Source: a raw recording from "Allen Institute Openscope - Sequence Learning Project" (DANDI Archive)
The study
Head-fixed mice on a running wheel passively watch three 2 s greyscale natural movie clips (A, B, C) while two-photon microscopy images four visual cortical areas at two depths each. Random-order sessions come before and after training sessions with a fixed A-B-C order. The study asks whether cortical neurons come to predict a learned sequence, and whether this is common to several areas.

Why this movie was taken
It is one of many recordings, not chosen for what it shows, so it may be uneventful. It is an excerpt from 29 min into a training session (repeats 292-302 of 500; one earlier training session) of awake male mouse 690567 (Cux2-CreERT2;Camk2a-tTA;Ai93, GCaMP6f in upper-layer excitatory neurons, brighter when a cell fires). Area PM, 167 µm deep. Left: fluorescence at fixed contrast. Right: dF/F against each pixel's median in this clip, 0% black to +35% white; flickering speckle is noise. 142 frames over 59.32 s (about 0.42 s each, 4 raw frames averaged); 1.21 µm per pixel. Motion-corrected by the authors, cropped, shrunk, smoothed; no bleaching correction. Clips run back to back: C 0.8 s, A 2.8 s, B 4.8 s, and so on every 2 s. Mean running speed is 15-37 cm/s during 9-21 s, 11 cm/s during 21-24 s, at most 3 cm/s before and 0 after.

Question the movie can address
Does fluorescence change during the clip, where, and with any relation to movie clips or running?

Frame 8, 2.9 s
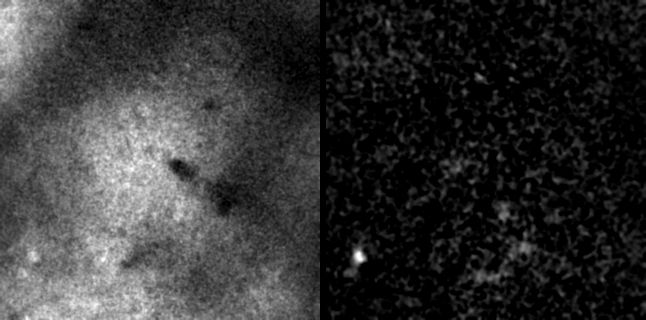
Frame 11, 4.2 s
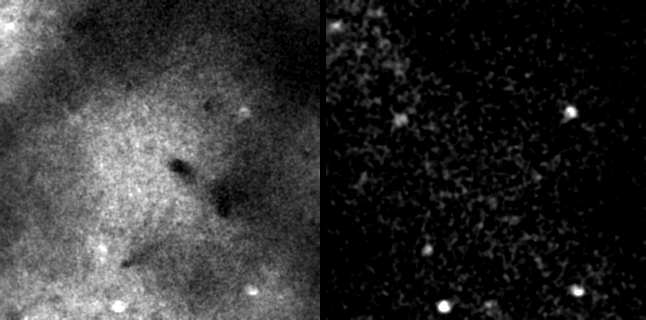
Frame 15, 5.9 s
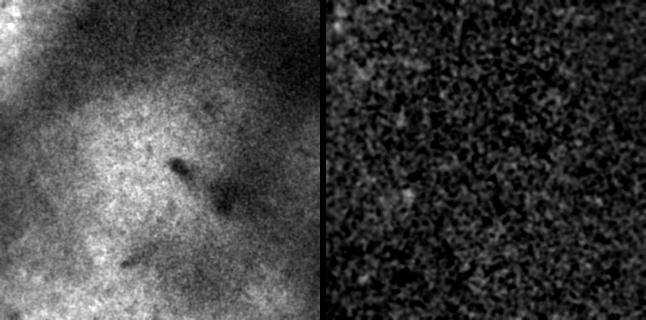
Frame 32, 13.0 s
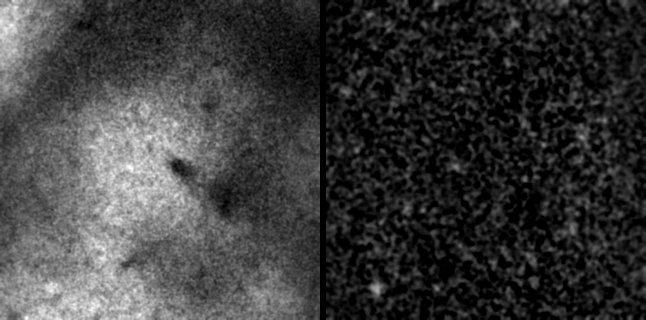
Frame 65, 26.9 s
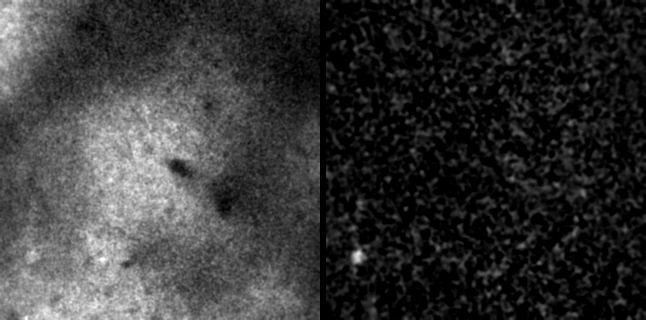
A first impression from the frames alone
A cell locked to the C-to-A change starts before A's light appears. Seen: it is lit at nine of ten C-to-A changes, missing one in mid-run. It is faint at 2.5 s, before A, and very bright at 38.7 s while the field still shows late C's light level. Its strength varies (very strong at 38.7 and 50.9 s, weak at 45.0 s). The summary reports that it was silent in a random-order recording, but the mouse ran throughout that one, and here running weakens the cell. Inference: late-C images, anticipation of A learned in the fixed order, or a state-gated visual response all fit. This is the best candidate for the study's own question.

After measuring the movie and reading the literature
Cell fires as clip C ends, before A
One mouse visual-cortex cell fired at 9 of 10 changes from movie clip C to clip A, most likely starting just before A could drive it, but one cell in an untrained mouse did the same at 6 of 6 ends of C whether A or C came next, so a response to C's last images is a simpler reading than learned anticipation, though not proved for the first cell.

The test that would settle the cause, this same cell at rest in random order, with A omitted, or before training, cannot be run on these movies. What follows separates what is seen from what is inferred.

Seen: one PM cell fires at 9 of 10 changes from clip C to clip A (8.8-34.9% dF/F, noise 2.5%) and at no other time in the minute. The next day it fires clearly at 7 of 10, in the same mouse at rest. In a random-order session it is silent at 11 of 11 C ends. Motion and surrounding tissue do not explain it.

Does it begin before A? Each frame averages 0.42 s, so averaging blurs onsets and could create a false early start if labels were off. Screen light leaking into dark pixels places A within 0.06 s of its stated time. Fitted cell onsets are -0.17 and -0.11 s on the two days; a very fast decay moves them to near zero but fits worst. Without any fit, 5 of 14 bins that end before A could act already exceed noise; without frame 93, 4 of 13. Three early-A cells of the same mouse fit at +0.14 to +0.27 s, but a neighbour that answers many clip onsets scatters from -0.23 to +0.16 s. An early start is likely; its size is not exact.

An early start is not prediction. In an untrained mouse watching random order, mostly at rest, one AM cell of 59 spots fires at 6 of 6 C ends, 4 followed by A and 2 by C, and at 0 of 24 other boundaries. Shuffled labels gave such a cell in 0 of 2000 runs. Its mean lead is similar, though in one clip it rose half a second early. So such firing can occur without training. This is one cell in another mouse and area, and C was never followed there by B or grey.

The silence in random order is confounded with running at about 40-60 cm/s. A mid-clip cell shows the same pattern, present in 8 of 8 slow trials and 0 of 2 fast ones. Against running as the whole story, the target also misses trials at rest, and another mid-clip cell responds during slower running yet is silent in random order.

Inferred: a late-C visual response with variable gain (about 75%); learned anticipation about 15%. The nearest opened paper, PMC8397750, already describes timed movie episodes with unstable gain; PMC10849505 reports a pre-sequence ramp in V1 that training did not change. Only the example is new. Excerpting matters too: ten changes out of 500 repeats cannot show how the cell changed with training.

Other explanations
Learned anticipation of A, about 15%. For: most likely begins before A can act; two trained sessions; 0 of 11 C ends in random order, including 3 that led to A. Against: a naive C-end cell with a similar lead; silence confounded with fast running and three days. Needs omission and pre-training data: not available.
Response to A's onset, about 7%. For: most peaks are in the frame at or after A; a very fast decay gives onset near zero. Against: fitted onset leads; 5 of 14 pre-A bins already exceed 3 SD; early-A cells of the same mouse fit at +0.14 to +0.27 s.
Loss of tuning or focus in the random session. For: three days apart, dim cell. Against: local registration 0.93, neighbour in place. Cannot be excluded.
Artefact, under 2%: ring-subtracted, compact, separate from its neighbour, no motion.

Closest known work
Nearest: PMC8397750 (opened, passages): mouse V1 cells answer repeated natural movie clips with sparse episodes stable in time but unstable in gain across weeks. Same: a fixed clip moment, variable strength, timing kept across days. Differs: V1, one 30 s clip, no A-B-C order.
PMC10849505 (opened, passages): mouse V1 L2/3, ABCD gratings; after training more cells peak at onset or just before the next transition; a ramp before the next sequence was present at baseline and did not change with training. Same: passive sequence, pre-transition activity. Differs: V1, 250 ms gratings, population result.
PMC10619982 (opened, passages): movie-fields in 97% of thalamo-cortical cells including AM-PM. Differs: electrophysiology; movie tuning intact across running, where I see some cells weaken.
PMC9481246 (abstract only): behavioural state contributes to apparent drift.
Left as new: only the example itself, a clip-boundary cell in PM over two A-B-C days beside an untrained C-end cell in AM.

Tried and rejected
Clock error: checked by the screen leak in two training movies, more loosely at grey onsets. Motion: no difference in event frames. Neuropil or leak as the signal: ring subtraction. Chance selection of the naive cell: 0 of 2000 shuffles. Running as sole cause of misses: rejected by misses at rest. Random-session silence as evidence for prediction: not accepted, confounded; the Fisher p of 1e-5 is not used. Low jitter (0.02-0.05 s) as proof of visual drive: dropped, since anticipation timed from late C would look the same.

